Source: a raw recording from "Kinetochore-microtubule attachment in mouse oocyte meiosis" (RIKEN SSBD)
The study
The authors ask how the stability of attachments between kinetochores and spindle microtubules is regulated over space and time during meiosis I in mouse oocytes, examining Aurora B/C kinases, the phosphatase PP2A and Cdk1.

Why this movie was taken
It is one of a set of recordings of oocytes expressing different tagged PP2A regulatory subunits (PR72, B56 or B55), apparently so their localisation can be compared. Here the subunit is given as PR72 ("B2alpha" in the file name), fused to three mEGFPs. No drug or other treatment is stated. Left panel: fluorescence, a maximum projection of 17 planes 1.5 µm apart; green is the fusion, magenta is H2B-mCherry (chromosomes). Right panel: transmitted light, middle plane only. Field 30 µm; 60 frames about 15 min apart, 0 to 887 min. The stage at the first frame is not recorded. One frame is missing and black. Whole-field jumps are probably the microscope re-centring on the chromosomes. Images are smoothed, gamma 0.8, with fixed contrast per channel, so weak signal may be mostly background; bleaching is uncorrected. The projection loses depth, and kinetochores and microtubules carry no marker of their own.

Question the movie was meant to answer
Where is the PR72 fusion in the oocyte relative to the chromosomes during meiosis, and does its distribution change over time?

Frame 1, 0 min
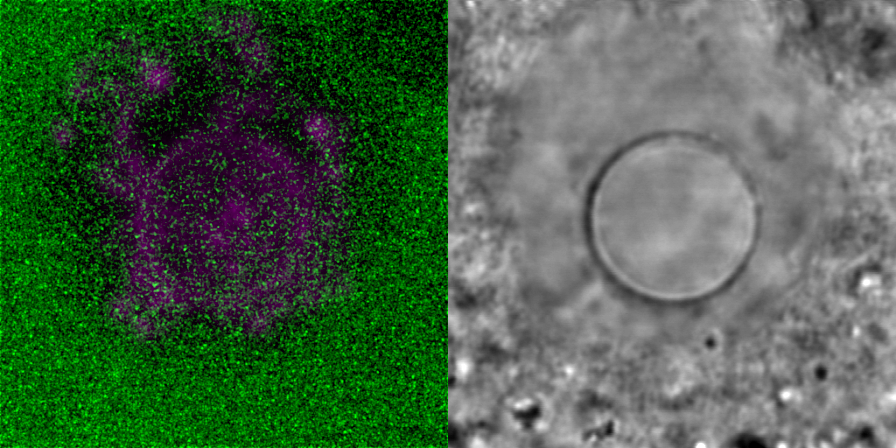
The oocyte is still arrested in prophase I, with its nucleus, the germinal vesicle, intact. Transmitted light shows a smooth nucleus set in granular cytoplasm and holding one large round nucleolus, about 11 µm across. H2B-mCherry marks decondensed chromatin that wraps the nucleolus and extends outward in strands, with a few brighter clumps that are probably chromocentres, where centromeric heterochromatin gathers. No individual bivalents have condensed yet.

In mouse oocytes generally, rising Cdk1 activity dissolves this envelope, the bivalents condense, and a spindle assembles around them without centrioles. Kinetochores then attach, often wrongly at first. Aurora B/C phosphorylation loosens attachments, and PP2A opposes it; PP2A's regulatory subunit decides where the phosphatase acts. This recording asks where one such subunit, PR72, goes as the chromosomes pass through meiosis I.

For now the PR72-mEGFP fusion is mostly cytoplasmic: its signal fills the surrounding cytoplasm and drops across the nucleus, with no enrichment on chromatin. The intact envelope probably keeps it out. The sparse speckle over the nucleus may be noise or cytoplasm included by the projection, so a small nuclear pool can't be excluded. Access to the chromosomes should change once the envelope breaks down.

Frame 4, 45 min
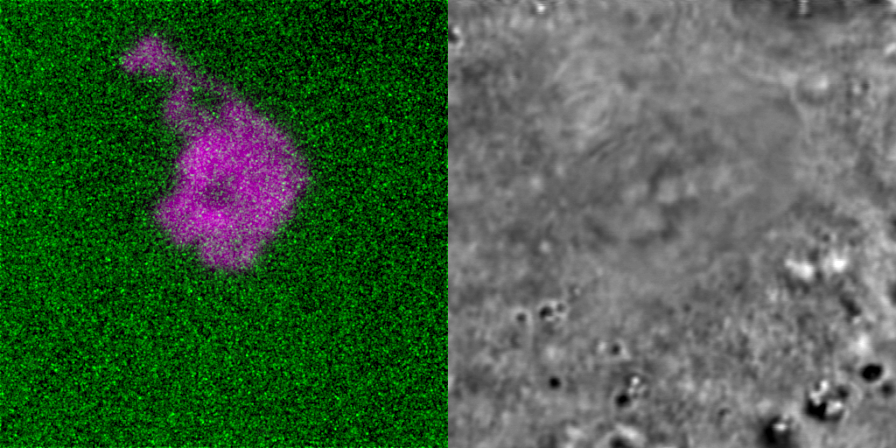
The oocyte has resumed meiosis: its germinal vesicle broke down between 30 and 45 min. At 30 min the nucleolus was still present, though its edge was less even, the nuclear border had folded, and the chromatin was already gathering around the nucleolus. By 45 min both nuclear border and nucleolus are gone from transmitted light. Rising Cdk1 activity, known to disassemble lamina, pores and nucleolus, is the probable driver, but nothing here reports it.

H2B-mCherry now marks a much brighter, compact mass about 10 µm across with a trailing arm, as expected if condensing bivalents are being drawn together. Single bivalents aren't resolved, and no spindle can be identified.

PR72-mEGFP was still excluded from much of the nucleus at 30 min and now fills that space, which supports the envelope as the barrier. PR72 can now reach the chromosomes but doesn't gather on them: its signal is even slightly lower over the packed chromatin than in nearby cytoplasm, probably because dense chromatin leaves little room for it. This is mixing without recruitment.

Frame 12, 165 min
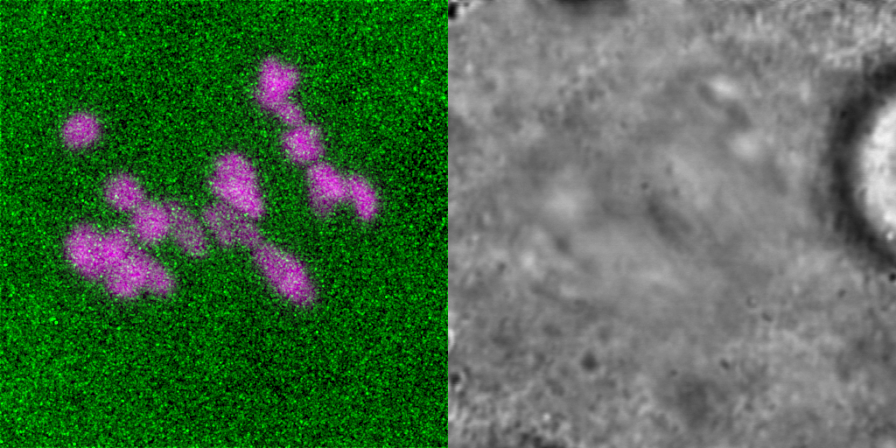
The bivalents have separated from one another and spread apart, which fits early prometaphase I. The chromatin was still one mass at 60 min, but by 90 min H2B-mCherry marks distinct condensed bodies around a remaining cluster. That cluster loosens by 120 min, and by 165 min the chromosomes span about 20 µm, twice the width of the earlier main mass. They form loose chains and clumps, with no metaphase plate.

In mouse oocytes, microtubules growing around the chromosomes push bivalents outward onto the surface of the forming spindle, before stable end-on attachment. That probably explains this dispersal. Transmitted light shows a granule-poor, faintly streaked region among them, perhaps the spindle. Some bodies look elongated at 150–165 min, but pulling can't be told from tilt or overlap in the projection.

PR72-mEGFP stays diffuse: no paired dots, chromosome coating or spindle-shaped enrichment appears. So far it gives no sign of concentrating where attachments would form, though a weak kinetochore pool could be lost in the noise.

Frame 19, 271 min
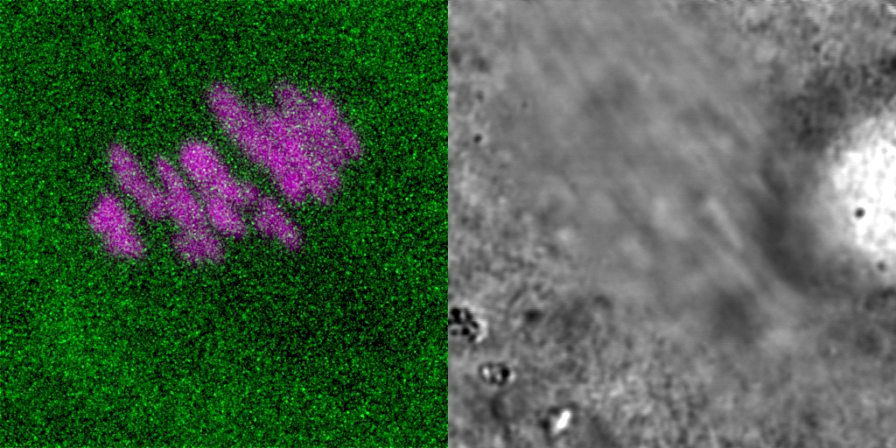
The bivalents are lining up on a bipolar spindle, moving from early prometaphase toward metaphase I. From about 195 min, H2B-mCherry marks more of them as rods sharing one tilt. By 271 min they form a ragged band, about 18 µm long and 7-8 µm deep, that runs across that tilt. The outlying chromosome, still apart and rounded at 241 min, has joined the band's end by 256 min and lies along the shared axis by 271 min. Transmitted light shows a granule-poor zone streaked parallel to the rods. The short bars within the band are the chromosomes themselves; the finer streaks reaching poleward are probably spindle fibres.

Shared orientation makes tilt or overlap a weaker explanation for the elongation. Opposing pull on homologous kinetochores is likelier, though attachment itself isn't visible.

PR72-mEGFP becomes uneven: its signal is weaker around the chromosomes and in much of the spindle region, and stronger in the granular cytoplasm beyond the ends of the band. The spindle probably excludes it partly. Bleaching may explain the overall dimming, but not this contrast. No kinetochore-like dots appear as the bivalents align.

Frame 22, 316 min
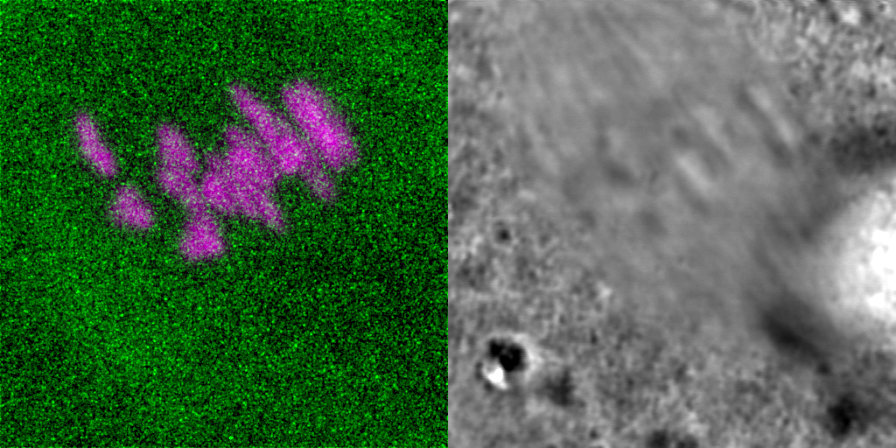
The bivalents remain short of a tight metaphase I plate and are still shifting along the spindle. H2B-mCherry shows them remaining rod-like and broadly parallel, which fits continued bipolar tension. From 286 min, though, gaps open at one end of the band. By 316 min a bivalent there lies several micrometres toward one pole, while a rounded one bulges toward the other. Probably attachments are still unstable and being remade. In mouse oocytes Aurora B/C keeps releasing them, even correct ones under tension, until PP2A-B56 counteracts it [PMC7072534]; neither activity is reported here. Stable end-on attachments typically form only after hours of prometaphase, and this cell is about 4.5 h past breakdown.

PR72-mEGFP is diffuse, without visible kinetochore dots on either the aligned or the displaced bivalents. Its depletion now shows more clearly: the signal is higher in the granular cytoplasm on both flanks of the spindle than along the bivalents, which fits partial exclusion by the spindle better than an uneven cytoplasm.

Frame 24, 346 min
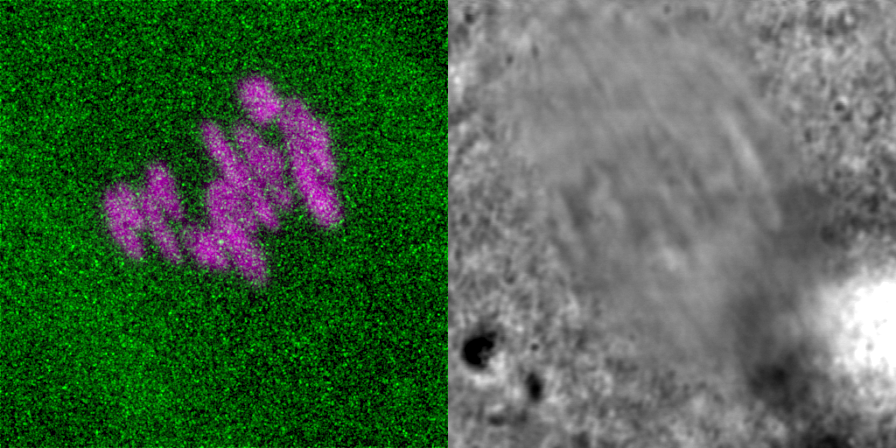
The oocyte is still correcting bivalent positions: alignment improves, then partly slips. By 331 min the outlying bivalent and the rounded one beside it seem to have been drawn back, since H2B-mCherry shows only near-parallel rods at that end, still separated from the main group by a gap. By 346 min a rounded body instead protrudes toward one pole at the opposite end. The displacement seen at 316 min was therefore probably reversible: bivalents continue to move while the band remains loose. With 15-min sampling, individual identities are uncertain.

Beside the protruding body, chromatin about 9 µm long lies along the spindle axis, with a long bar in transmitted light. It could be a strongly stretched bivalent or two lying end to end. The rounded body may have lost tension, or be seen end-on.

PR72-mEGFP remains diffuse and stronger in cytoplasm on both flanks of the spindle. A pale speck over one chromosome cluster is single, unpaired and present only at 346 min, so it isn't evidence of kinetochore recruitment.

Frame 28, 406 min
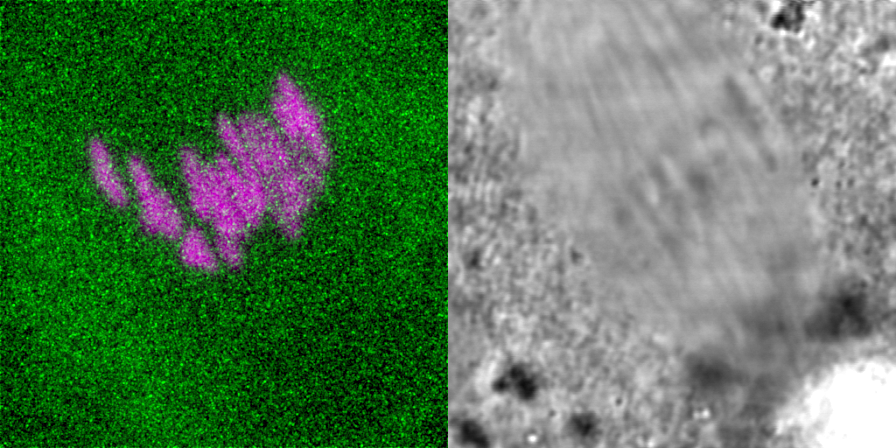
The oocyte remains in late prometaphase I: bivalents are still correcting their positions, and no homologues have separated. H2B-mCherry shows the rounded body protruding toward one pole until at least 376 min. By 406 min only tapered rods along the spindle axis remain at that end, so it has probably regained bipolar tension or turned side-on. This happened within a 30-min gap, because one frame is missing.

At the opposite end, chromatin joined by a thin bridge at 376 min becomes a slanted rod and a separate small body by 406 min, probably two neighbouring bivalents rather than one stretched one. The band is bowed, its ends nearer one pole than its middle, so alignment is still incomplete. Clear streaks now run along the broad, granule-poor spindle beyond the chromosomes, supporting ordered microtubule bundles, although focus also affects their visibility.

PR72-mEGFP is now low along the whole streaked zone, poleward of the chromosomes as well as over them, and high in the cytoplasm on both flanks. Its depletion therefore has the shape of the spindle, not of the chromosomes alone. The more uniform bivalent orientation comes without visible kinetochore recruitment.

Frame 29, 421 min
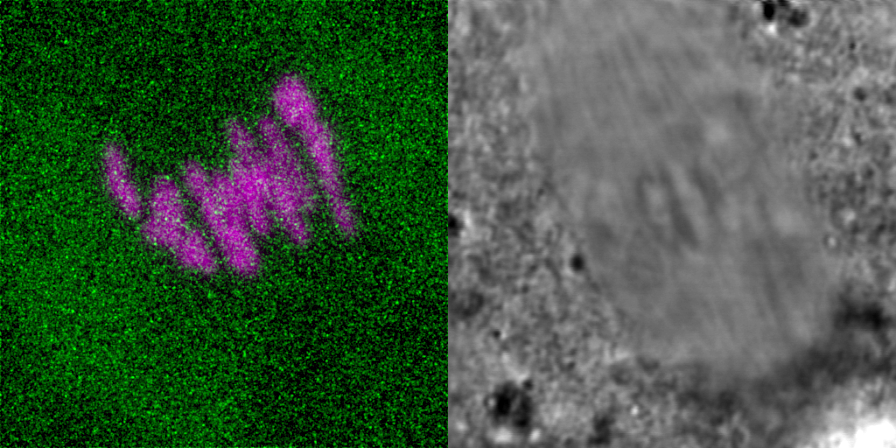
The oocyte is still in late prometaphase I, with bivalents held roughly parallel to the spindle axis but not yet level with one another. At one end of the band, H2B-mCherry now marks a rod about 11 µm long, thick toward one pole and tapering toward the other. It could be one bivalent stretched hard between opposing kinetochore pulls, or two lying end to end. No chromatin group has split poleward as a set, so this is not anaphase. At the other end, the small body separate at 406 min now adjoins its slanted neighbour, so bivalents are probably still being shifted by changing attachments.

Transmitted light shows the granule-poor spindle more clearly outlined, ending bluntly against dark cytoplasm, though focus may contribute.

PR72-mEGFP is about a quarter to a third lower through that zone, from the chromosomes poleward, than along either flank. This strengthens partial exclusion from the spindle. No dots mark the chromosome ends, even on the long rod.

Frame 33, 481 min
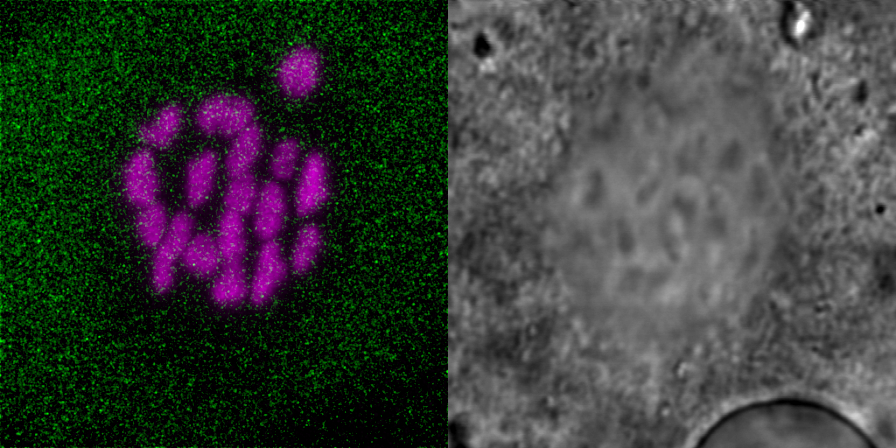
The spindle has probably turned so that the bivalents are now seen from near a pole, without separation of homologues. H2B-mCherry rods stay parallel through 451 min, but the group deepens at 466 min. By 481 min it becomes a loose ring with inner members, about 14 µm across, made of shorter bodies. The elongated, streaked spindle zone becomes round and loses its streaks, which favours rotation over chromosome dispersal. The oocyte may have rolled, or the spindle pivoted inside it. About 17–18 bodies are resolvable, closer to the mouse's 20 bivalents than to 40 separated homologues.

One bivalent remains unaligned. The thick end of the long rod at 421 min rounds up and detaches by 451 min, then stays apart, so that rod was probably two neighbouring bivalents. Its round shape suggests weak or absent bipolar tension.

PR72-mEGFP is now markedly lower between the chromosomes, strengthening the case for spindle exclusion; looking along the spindle would also project less cytoplasm there. No kinetochore-like dots appear, including on the outlier.

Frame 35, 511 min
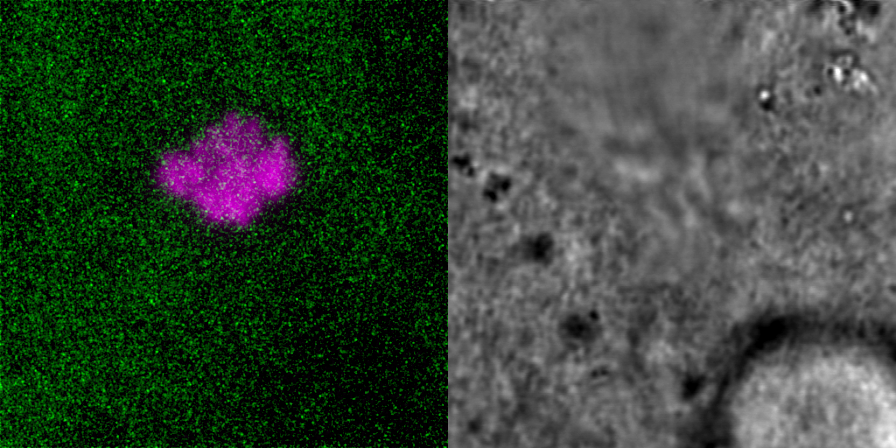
The oocyte has entered anaphase I, about 7.5 h after envelope breakdown: homologues have come apart and gathered for segregation. At 496 min H2B-mCherry marks 30 or more smaller bodies, more than 20 intact bivalents could give, several lying in pairs. By 511 min there is a compact, lobed mass about 9 µm across. It is probably one set drawn to a pole, with the other outside the field or overlapping in depth. A streaked, granule-poor zone extends from one side, so the spindle is probably no longer viewed end-on.

In mouse oocytes, APC/C lowers cyclin B and securin, letting separase cut arm cohesin, while PP2A-B56 protects centromeric cohesin. The bivalent still unaligned at 481 min apparently didn't prevent onset; its fate is unclear.

PR72-mEGFP remains low among the separating homologues, then diffuse around the mass, with less obvious exclusion. Specks over it resemble cytoplasmic noise, so anaphase brings no visible chromosomal recruitment.

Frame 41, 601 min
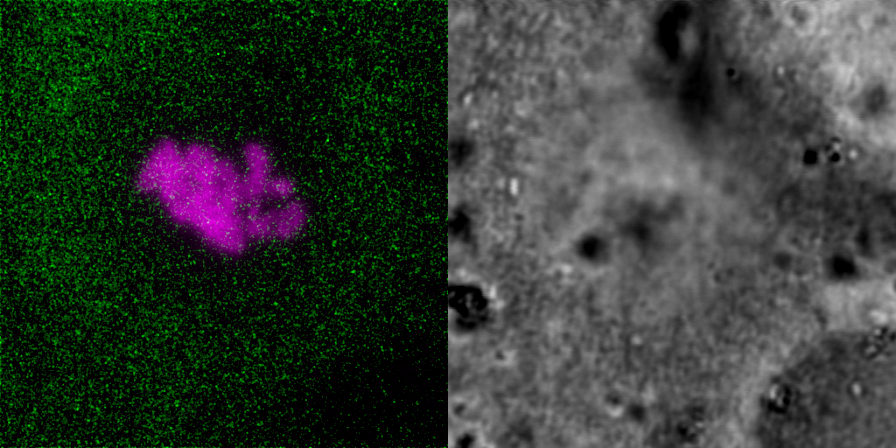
The oocyte has probably finished segregating homologues and is passing straight into meiosis II. From 526 to 571 min H2B-mCherry keeps marking one compact mass, brighter until 556 min, as expected of a chromosome set packed together after anaphase I. From 586 min it loosens along one side, and by 601 min several condensed bodies project from a dense bar about 11 µm across. The chromosomes stay condensed and no nucleus re-forms. In mouse oocytes, Cdk1 activity rebounds after only a partial fall, so a second spindle assembles without an interphase; the loosening is probably its microtubules spreading the chromosomes.

From 541 min a paler domain with a blurred border comes up against the chromosomes, on the side where the meiosis I spindle had extended, and it stays beside them to 601 min. It could be the forming polar body, but no H2B-mCherry appears in it, so extrusion remains unconfirmed. No clear spindle is visible, only smoother cytoplasm near the chromosomes.

PR72-mEGFP is diffuse, and from 571 min it is again clearly lower over and around the chromosomes than farther out, perhaps renewed spindle exclusion. A separate, darker patch matches a smooth, sharp-edged sphere in the cytoplasm, probably a droplet left by microinjection, so that patch says nothing about the spindle. No dots mark the newly resolved bodies.

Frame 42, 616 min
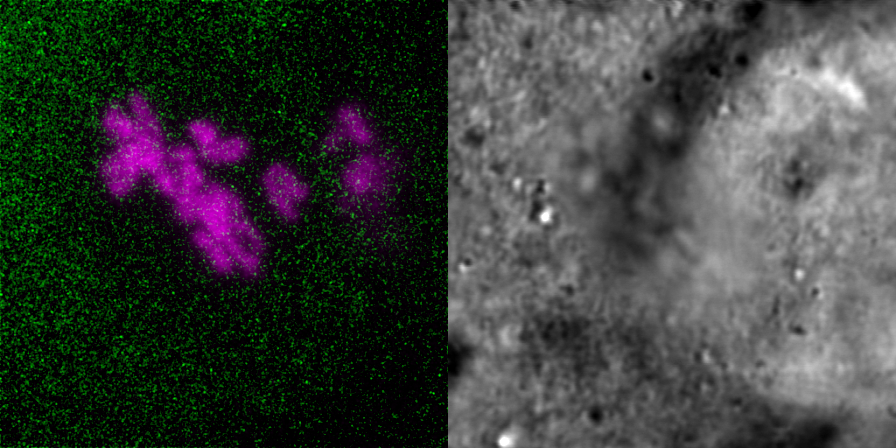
The egg's chromosome set is spreading out, probably as the meiosis II spindle forms. The dense bar at 601 min has opened into a jagged band about 16 µm long, and H2B-mCherry shows condensed bodies along it. One body lies just off the band and another several micrometres away, perhaps not yet gathered, or left behind at anaphase I.

Farther out, about 10 µm from the band, H2B-mCherry marks a dimmer, blurred group. Transmitted light shows a rounded domain with a curved edge there, holding a dark spot near that chromatin. This is probably the first polar body with its chromosomes, now in view after the cell or field shifted. The second set may therefore have been outside the field before, though extrusion itself wasn't seen and a broad spindle zone can't be excluded.

PR72-mEGFP is weak across this domain and stronger in cytoplasm on the opposite side of the chromosomes. It is also low over the chromosomes themselves, as at 601 min, which still fits exclusion by a forming spindle. Specks over chromosomes still resemble noise.

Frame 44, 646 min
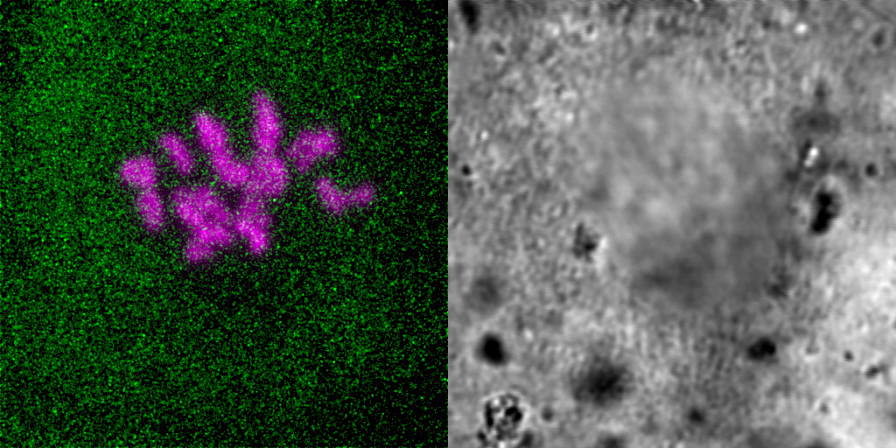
The egg's chromosomes keep spreading apart, which fits prometaphase II, with the new spindle's microtubules probably pushing and sorting them. By 631 min the band at 616 min has opened into branching groups, and by 646 min H2B-mCherry resolves at least a dozen rods, knobs and one V-shaped body across about 17 by 12 µm. They are probably dyads (paired sister chromatids), several overlapping. They lie over a smooth, granule-poor zone, probably the spindle. It shows no streaks, so tilting may add to the apparent scatter.

The body several micrometres away at 616 min was probably not left behind, as outlying chromatin now sits at the edge of this group. The distant, dim chromatin is gone from view, although the paler rounded domain still borders the chromosomes. The chromatin may simply lie outside the imaged depth, so the domain is still the candidate polar body, unconfirmed.

PR72-mEGFP is brighter again, so its earlier dimness was partly position or depth, not just bleaching. It stays diffuse and stronger to one side, without chromosome dots.

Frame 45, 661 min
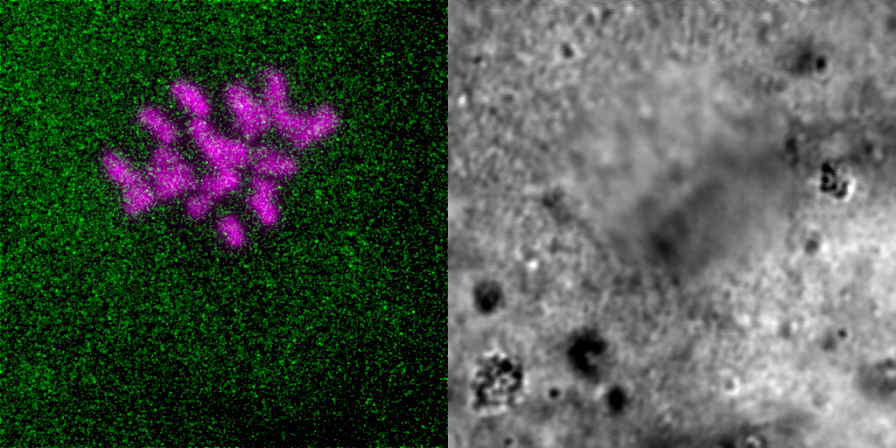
The egg's chromosomes are still unaligned in prometaphase II and are being reoriented more than spread further. The group keeps its span of about 16 by 12 µm, but H2B-mCherry now resolves roughly 15 bodies, and several short rods along one flank and at the lower edge share a similar tilt. Other chromosomes remain clustered or crossed, and no plate has formed. Fewer than 20 resolvable bodies, several overlapping, fits one haploid set of dyads. The V-shaped body that stood apart at 646 min now seems to adjoin a neighbour, and another small body lies free at the opposite edge, so individual dyads are probably still changing places as microtubules capture and release them. Some of the shared tilt could come from the spindle turning.

The chromosomes still overlie granule-poor cytoplasm, probably the spindle, but no distinct fibres or poles show within it.

PR72-mEGFP remains diffuse and stronger to one side. It marks neither the dyads nor any paired dots, so meiosis II has so far brought no visible recruitment either.

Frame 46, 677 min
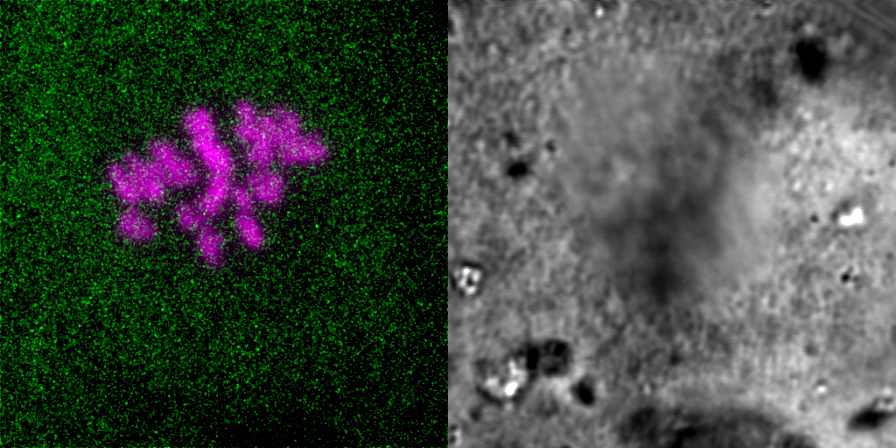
The egg is still in prometaphase II, and its dyads are changing neighbours without reaching a plate. H2B-mCherry shows the tangled centre of 661 min resolving into a chain of chromatin about 7 µm long, probably several dyads end to end or overlapping, with a cluster on either side and smaller bodies along one edge. The whole group still spans about 15 by 11 µm, so this is rearrangement rather than net gathering. Changing microtubule attachments probably drive it, but turning of the spindle could contribute: the shared tilt I noted at 661 min is mostly lost, and nearby granules have shifted by unequal amounts. No set of sister chromatids has separated.

The smooth, granule-poor zone beneath the chromosomes looks broader and carries blurred dark bands, still without clear fibres or poles; focus may account for much of this.

PR72-mEGFP stays diffuse and stronger in cytoplasm to one side, with no dots or coating on the rearranged dyads.

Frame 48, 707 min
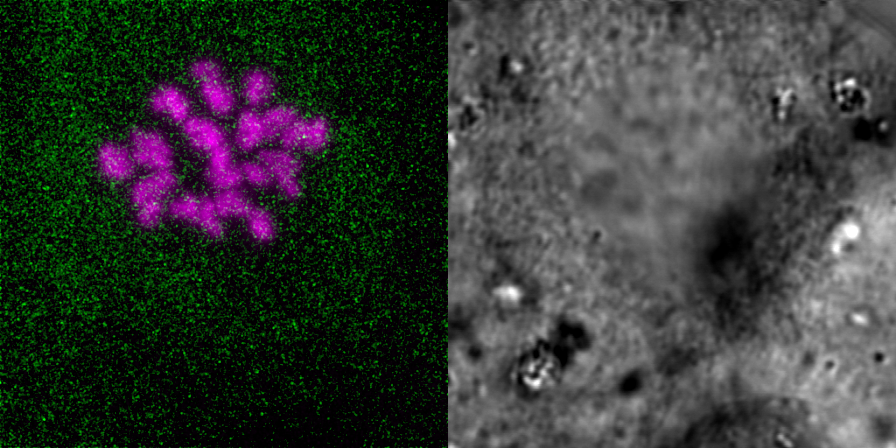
The egg's dyads are now spaced more evenly across the new spindle, which fits late prometaphase II or an early metaphase II plate seen from near a pole. At 692 min H2B-mCherry still marks branching chains around a crowded centre. By 707 min a loose oval about 15 by 12 µm has formed, with short bodies around a central chain. About 17–20 bodies are distinguishable, close to the 20 dyads expected and giving no sign of sister separation. Microtubules have probably pulled neighbours apart and repositioned them.

The smooth, streakless zone now looks rounder and largely matches the chromosomes' footprint, as at 481 min when the meiosis I spindle appeared end-on. The "unaligned" scatter I described since 646 min may therefore be partly this viewing angle, though alignment in depth can't be judged from a projection.

PR72-mEGFP is faint among the dyads and stronger in cytoplasm to one side. Spindle exclusion could contribute, but no dots mark the better-separated dyads.

